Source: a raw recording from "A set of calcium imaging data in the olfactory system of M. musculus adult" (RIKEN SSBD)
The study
In vivo two-photon GCaMP imaging at several levels of the adult mouse olfactory system (sensory neuron cell bodies, their axon terminals in glomeruli, mitral/tufted cells), comparing activity during nasal airflow and during odors at several dilutions.

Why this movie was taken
It is one trial of many in an odor series, not chosen for its content. The mouse is living and tracheotomized, with artificial sniffing at one cycle per 0.6 s (inferred). GCaMP3 (brighter when calcium rises) is imaged in olfactory bulb mitral/tufted cells, inferred to be dendrites in glomeruli. Odor: butyric acid 1:100 (inferred from the file label), for 12 s. Stimulus times were not recorded; onset at about 55 s is inferred from sampled trials of the series. Both panels show the same 457 x 24 µm strip. Top: gray fluorescence. Bottom: dF/F against the mean of 48-53 s, blurred; black no change, red +30%, yellow +80%, white +150% or more, blue -25%, cyan -50%. 260 frames, 0.108 s apart, each the mean of 3 scans, cover 48.0-75.9 s of an 81 s recording. No motion or bleaching correction; detector offset not subtracted.

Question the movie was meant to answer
Does fluorescence along the strip change around the odor period or with the sniff cycle, and if so where, when and in which direction?

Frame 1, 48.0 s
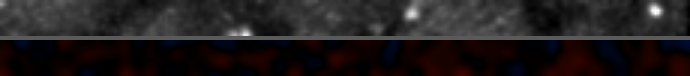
Mitral and tufted cells, the output neurons of the olfactory bulb, are near rest here, several seconds before the inferred odor onset. Each typically sends one apical dendrite into a single glomerulus, where its tuft receives glutamate from sensory axons that share one odorant receptor. Periglomerular and short-axon cells shape this input locally, and granule cells inhibit the lateral dendrites deeper down. Depolarization and spiking admit calcium, which brightens GCaMP3. Because the mouse is tracheotomized, nasal airflow is set by the experimenter, so airflow-driven input, which can include mechanical responses of sensory neurons, can be separated from breathing. Butyric acid should then show which glomeruli along the strip are excited, suppressed or unaffected.

The labelled neuropil glows diffusely, probably from packed dendritic tufts, with darker gaps that may be vessels or the spaces between glomeruli. A few compact bright spots about 10 µm or less across are probably cell bodies or thick dendrites with much indicator; brightness alone does not make them active. Fluorescence departs only weakly from baseline, in small scattered patches of both signs with no glomerulus-sized domain. That fits resting fluctuation plus detector noise, and one frame cannot reveal sniff locking.

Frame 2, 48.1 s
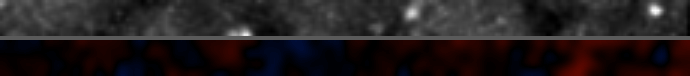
The mitral and tufted cells stay close to rest, though the tufts beyond the dark gap may be taking up a little calcium. Their neuropil rose from about 1% to 3–5% above baseline along most of the stretch from the gap to the strip's end, while no other stretch moved by more than about 2–3% on average. A shared small rise over a stretch this wide is what an airflow-driven input to one glomerulus would produce, with a volley of sensory glutamate arriving once per artificial sniff. One frame covers only about a sixth of the inferred sniff cycle, so the rise would need to return every 0.6 s or so to count.

Elsewhere, weak rises and falls have swapped places in small patches. GCaMP3 loses about half its signal in roughly 0.13 s once calcium is removed at body temperature [PMC4630588], so a real dendritic signal can fade over one or two frames, but scattered patches that reverse sign without neighbours following are mostly photon noise. The compact bright cells or dendrites show no clear rise.

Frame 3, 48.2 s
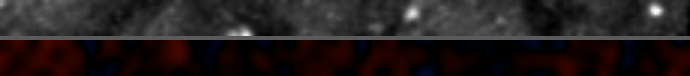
The tufts still show no response confined to one glomerulus, but weak positive departures now extend along more of the strip. Neuropil at the end farthest from the dark gap has gone from about 0 to 5% above baseline, and the stretch beyond the compact spots at the strip's edge, below baseline a moment ago, is now slightly above it.

A shared airflow-driven depolarization of many tufts could produce such a broad, shallow rise, since many sensory neurons respond to airflow pressure and spread input across glomeruli. A small shift of the tissue in depth or photon noise could do the same, and one frame cannot separate them; a sniff-driven rise should return about 0.6 s later. The neuropil beside the dark gap has already faded to about 2%. A brief volley could fade that fast with GCaMP3, so the fading neither supports nor excludes a local airflow input there. The compact bright cells or dendrites show no clear change.

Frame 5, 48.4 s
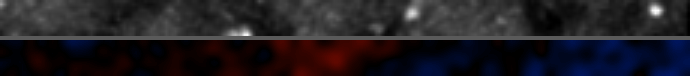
The tufts in the middle of the strip now behave as a unit for the first time. The neuropil between the compact spots at the strip's edge and the next compact bright spot brightened together to about 7% by 48.3 s and stayed there at 48.4 s. The patch is about 80 µm wide, a plausible size for one glomerulus. A rise shared by the whole patch and held for two frames fits airflow-driven sensory input to one glomerulus.

Beyond that spot, neuropil fell slightly below baseline, most clearly past the dark gap to the strip's end. There the tufts went from about 5% above baseline at 48.1 s to 5% below at 48.4 s. GCaMP3 can follow a fall over 0.3 s, so calcium may be dropping between two volleys, or periglomerular and short-axon cells may be holding the tufts down. The two regions would then be driven at opposite phases of the sniff. A slight tissue tilt could also give opposite signs, although the compact bright spots keep their place and brightness. The broad rise at 48.2 s did not hold. Recurrence near 48.9 s would support sniff-driven input.

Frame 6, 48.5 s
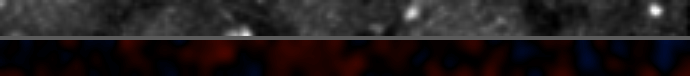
The middle tufts are already losing their small rise, though the neuropil between the edge spots and the next compact bright spot stays about 4% above baseline for a third frame. A fall of nearly half in 0.1 s is about what GCaMP3 gives after a brief calcium pulse, so an airflow-driven volley remains a good explanation. Neuropil on the other side of the edge spots is now weakly raised too, so the patch stands out less sharply as one glomerulus.

Past the second bright spot, the neuropil returns to around baseline, and beyond the dark gap the dip has ended. A dip and recovery within a few tenths of a second suits a cycle in which calcium ebbs between two sensory volleys. A small tissue shift could also make the two sides relax together, but the compact bright cells or dendrites show neither a clear rise nor a displacement. The test is whether the middle tufts and those beyond the gap repeat this alternation at the sniff interval.

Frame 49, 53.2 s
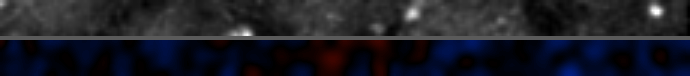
Before any odor, the mitral and tufted cells are already following the artificial sniff. From 48.5 to 53.2 s the tufts beyond the dark gap rise and fall by about 5% every 0.6 s, for some eight cycles. Tufts between the second bright spot and the gap do the same at about 2–3%, slightly earlier. The middle tufts also swing by about 3%, but roughly half a cycle away from those beyond the gap; at 53.2 s they are near or slightly above baseline while those on both sides of the gap are low. The opposite end and the thin process show little of this rhythm.

Such glomerulus-sized domains, each with its own phase, fit airflow-driven input, since mechanosensitive sensory neurons drive about half of glomeruli in rodents [PMC13116878]. Noise cannot keep one period. Tissue movement is a weaker explanation: the compact bright cells or dendrites barely shift or change brightness with the cycle, although a small depth change is not excluded. No larger calcium rise has built up, so an odor response should stand out clearly.

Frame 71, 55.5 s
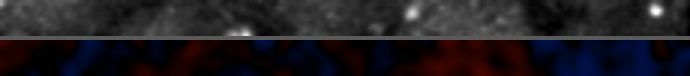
The tufts between the second bright spot and the dark gap are probably starting to respond to butyric acid. Their neuropil sat at or just below baseline 0.1 s ago and has now brightened to about 5% as a continuous patch about 70 µm wide, the size of one glomerulus. The timing fits the inferred odor onset near 55 s: receptor-matched sensory axons would release glutamate, depolarizing the tufts and letting calcium in. GCaMP3 can rise this quickly.

Before this, the strip repeated its airflow rhythm: middle tufts up about 5% and neuropil beyond the gap down about 9% at 55.0 s, then levelling off by 55.3 s. The dip beyond the gap is now back, so it belongs to that pre-odor cycle and needs no odor-driven inhibition. The patch next to the second bright spot, by contrast, brightens near the low point of its own airflow cycle, when it should be dim. That is new input rather than another turn of the rhythm. One frame is not yet a response; it must outlast the next cycle.

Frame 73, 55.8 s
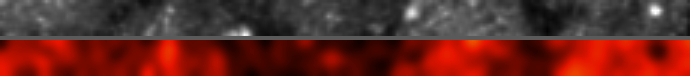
The tufts between the second bright spot and the dark gap are now clearly responding, most likely to butyric acid. They rose first and steeply, to just over 20% on average and 30–40% in places by 55.6 s, and held that level at 55.8 s. Tufts beyond the gap and toward the opposite end followed about 0.1 s later and have reached 20–30%, and thin processes there, probably dendrites, stand out more sharply from the neuropil. The middle tufts lag, at about 10% and still rising.

At this strong dilution, many receptor types probably bind the odor. The staggered start could reflect stronger or earlier sensory input to the first glomerulus, with the others reaching threshold later. Both sides of the gap rising together, while the bright spots stay in place, goes well beyond the small, out-of-phase airflow rhythm and requires added calcium. The compact bright cell near the end hardly brightens within its active surroundings, perhaps because its indicator is already near saturation or it lacks this input. Whether sniffing modulates the response needs another cycle.

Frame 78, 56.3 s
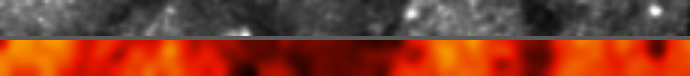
The odor-driven excitation deepens and now appears to come in pulses. Tufts between the second bright spot and the dark gap held just over 20% until 56.0 s, then rose again to about 42%, with parts near 60%, by 56.2–56.3 s. This second rise began a little under 0.6 s after the first, as expected if each artificial sniff brings a fresh volley of sensory glutamate. Tufts beyond the gap peaked at 55.9–56.0 s, sagged by 56.2 s and are recovering, so they keep a later phase, perhaps because their sensory input is weaker or slower.

Toward the opposite end, a thin process, probably a dendrite, peaked near 70–80% at 56.0 s and partly declined, while the endmost tufts climbed and held near 50%, suggesting calcium outlasts the sniff there. The middle tufts reached about 22% at 55.9–56.0 s, as much as the first glomerulus in its opening volley, and then fell to about 12% without a second pulse. So they do receive odor-evoked input, but it is quickly cut off, by inhibition or by failing sensory drive.

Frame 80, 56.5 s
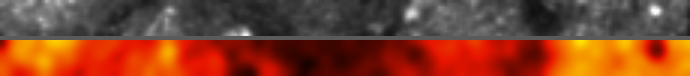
Butyric acid input now drives the glomeruli on either side of the dark gap out of step. Tufts between the second bright spot and the gap fell from about 42% to 27% in 0.2 s, while those beyond the gap climbed from about 41% to 60%, with parts near 80%. Both phases come about 0.6 s after their counterparts at 55.9–56.0 s, strengthening the case for sniff-locked modulation. Odor may excite each glomerulus's sensory axons at a different latency, with local inhibition ending the earlier volley.

The fall is no faster than GCaMP3 allows once calcium entry stops. The second bright spot dims with its surroundings, perhaps because it shares their input or because neuropil above and below adds to its light. The beyond-gap peak exceeds its earlier one, so calcium is probably still building there. Tufts at the opposite end and the thin process hold near 50%, brightest parts 65–75%, suggesting calcium summates between sniffs there. The middle tufts have sunk to about 9% with no new pulse, as expected if their first input is not being renewed.

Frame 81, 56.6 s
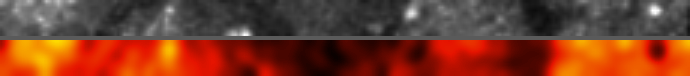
Butyric acid input is probably peaking again at the strip's opposite end. Tufts there and the thin process, probably a dendrite, stand at about 50–55%, 70–75% in their brightest parts. The process last peaked at 56.0 s, so this return after about 0.6 s extends the sniff-linked pattern. Its calcium stayed well above baseline in between, which fits each sensory volley adding to what remains.

Tufts beyond the dark gap have begun to slip, from about 60% to 50%, as they did after 56.0 s. Tufts between the second bright spot and the gap continue down to about 22%, roughly half of their peak 0.3 s ago, and the neuropil bordering the gap halves along with them while the gap's edge stays where it was. The whole glomerulus is therefore emptying of calcium between volleys, by clearance alone or with help from local inhibition. The middle tufts have nearly returned to baseline after their single early rise.

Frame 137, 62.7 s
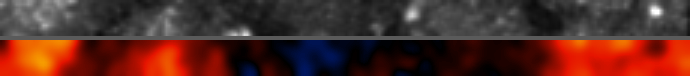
The glomeruli have adapted unevenly to about 7 s of butyric acid. Tufts between the second bright spot and the dark gap, the first to respond and once above 40%, now swing only between about 3% and 16%. Tufts beyond the gap still pulse strongly, but their peak has slipped from about 60% to 45%, so calcium is no longer building there. Tufts at the opposite end hold near 40–50% with little pulsing, while the thin process has fallen from about 60–65% to 40% and the neuropil between them more steeply.

Sensory adaptation, presynaptic GABA or dopamine feedback and periglomerular inhibition could each weaken the drive, probably by different amounts per glomerulus. The middle tufts have lost their pre-odor airflow rhythm: their swing shrank to a fraction, and they lie a few percent below baseline, near the low point of their former cycle. Suppression of their airflow-driven input by the odor, through lateral inhibition or in the nose, would do this; tissue movement alone would have left the rhythm. Beyond-gap tufts still peak about 0.2 s after those before it, a lag kept cycle after cycle.

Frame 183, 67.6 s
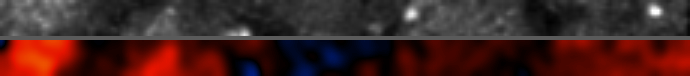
The glomeruli have been driven in pulses for about 12 s since onset, and the odor is now due to end. Over the past 5 s adaptation has continued slowly. Tufts beyond the dark gap still pulse, but their last peak, at 67.3 s, reached only about 36%, against roughly 45% at 62 s. They have now fallen to about 12%, near their recent troughs, so this low value could be an ordinary trough or the first sign of the odor clearing. Tufts before the gap still peak first, at about 13% near 67.1 s.

Tufts at the opposite end have slipped to about 35%, and the thin process to about 25%. Both pulse little, which suggests sustained calcium entry or slow clearance there. The steep fall beyond the gap fits calcium clearance after each volley.

The middle tufts stay about 3% below baseline with hardly any rhythm, as if their airflow-driven input were still suppressed. A small patch at the margin of the edge spots also reads low, but there a slight displacement of a bright cell is enough to explain it.

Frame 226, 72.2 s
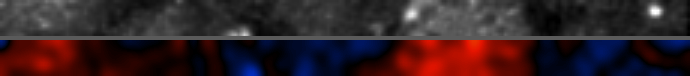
The tufts swapped roles within about a second of the odor's expected end, and the swap has lasted. Tufts beyond the dark gap pulsed for the last time at 67.3 s and reached baseline by 68.1 s, and the thin process dropped at 67.7 s. Tufts between the second bright spot and the gap, nearly silent late in the odor, then jumped from about 2% to 37% between 68.1 and 68.4 s. They have pulsed each sniff since, up to about 50%, filling one sharply bounded glomerulus; they are at a trough near 20% now. Tufts at the opposite end stayed near 30% until about 68.6 s, then fell to 10–13%.

The reactivated glomerulus responded first at onset, so its receptor may have high affinity. Strong odor could have pushed its sensory neurons into depolarization block, with firing restored as concentration falls. Release from inhibition is as good an account, since the rebound starts just as its neighbour falls silent. Its pulses keep the early sniff phase they had during odor, so lingering odor probably drives them.

Beyond the gap the tufts now average about 5% below baseline with a small airflow-like rhythm. The middle tufts stay a few percent low.

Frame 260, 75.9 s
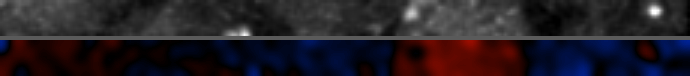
The last odor-driven glomerulus is winding down while still following the sniff cycle, probably because only a little butyric acid remains. Between the second bright spot and the dark gap, the tufts climb from about 13% at 75.4 s to 32% at 75.6 s, then sink back to about 11% now. Both peak and trough are lower than around 72 s, so the low value here combines a cycle's trough with a real decline. The quick rise and slower fall, inside one sharp glomerular boundary, suit a brief glutamate volley followed by calcium clearance.

Outlasting the others fits a high-affinity receptor. An aftereffect that merely enlarges the airflow response is less likely, since the pulses still come about 0.14 s earlier in the cycle than they did before odor.

Tufts at the opposite end have dropped from about 13% to 3%. Beyond the gap, the small rhythm continues around a level about 5% below baseline, at the phase it had before odor, so it is probably airflow input again. The middle tufts stay 3–4% low with only a trace of their rhythm. Uniform bleaching is unlikely, because other neuropil has returned to baseline; lasting suppression or slow tissue drift remains possible.

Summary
Mitral and tufted cell dendrites receive glutamate from receptor-matched sensory axons within glomeruli, while local interneurons shape that input. Calcium entry brightens GCaMP3. From 48 to 55 s the tufts followed a weak 0.6 s rhythm of 2–5% on both sides of the dark gap and, about half a cycle away, in the middle of the strip. At about 55.5 s, tufts between the second bright spot and the gap brightened, followed within 0.1–0.2 s by tufts beyond the gap, the opposite end and a thin process, probably a dendrite. Early peaks averaged about 40–65%, up to 80% in places, with pulses 0.6 s apart. The middle tufts rose once to about 22% and lost that signal within about 2 s.

By 62.7 s the responses had adapted unevenly: the first responder swung only between 3% and 16%, while the opposite end held near 40–50%. Near 67.7 s, 12 s after onset, the thin process dropped and the tufts beyond the gap stopped their large pulses, probably marking odor offset. At 68.1–68.4 s the first responder rebounded and pulsed to about 50%, weakening by 75.9 s. The opposite end fell only after about 68.6 s.

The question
Yes to both parts, with limits. During odor, fluorescence rose from about 55.5 s on both sides of the gap and at the opposite end (55.8, 62.7 s). Middle tufts rose briefly, then settled a few percent below baseline and lost their rhythm (62.7, 67.6 s). One glomerulus was most active after the expected odor end (72.2, 75.9 s).

The tufts also followed the sniff interval. A regular 0.6 s rhythm was present before odor (48.0–53.2 s), grew strongly during it (56.3–56.6, 67.6 s) and continued afterwards. The bright spots hardly move with it and its phase differs between glomeruli, so calcium is its likely main source, though a small depth movement is not excluded. No airflow trace exists, so phase within the sniff is unknown. Three other trials of this field with the same odor repeat the sequence; without air or another odor, specificity is untested.

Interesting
1. The first glomerulus to respond fell nearly silent during odor, then rebounded within a second of its end. Depolarization block of high-affinity sensory neurons could explain this. So could inhibition, which in other work accounts for high-affinity glomeruli losing output as concentration rises [PMC11908152]. The sequence is convincing; the mechanism is a guess. Weaker dilutions should sustain its response under either account; imaging its sensory terminals would test whether input itself fails.

2. Tufts beyond the gap peaked about 0.17 s after those before it throughout the odor, but only about 0.06 s after them before odor. The first glomerulus moved about 0.14 s earlier in the cycle with odor and stayed there during its rebound. Glomeruli may carry odor information in sniff phase. Confidence in the shift is good, in its use low. A recorded airflow trace and altered sniff rates would test it.

3. The middle tufts' airflow rhythm almost vanished during odor and barely returned by 75.9 s. Odor may suppress mechanosensory input, in the nose or by lateral inhibition. Confidence in the loss is good, in its cause low. Imaging the sensory terminals and a longer recovery period would separate these.

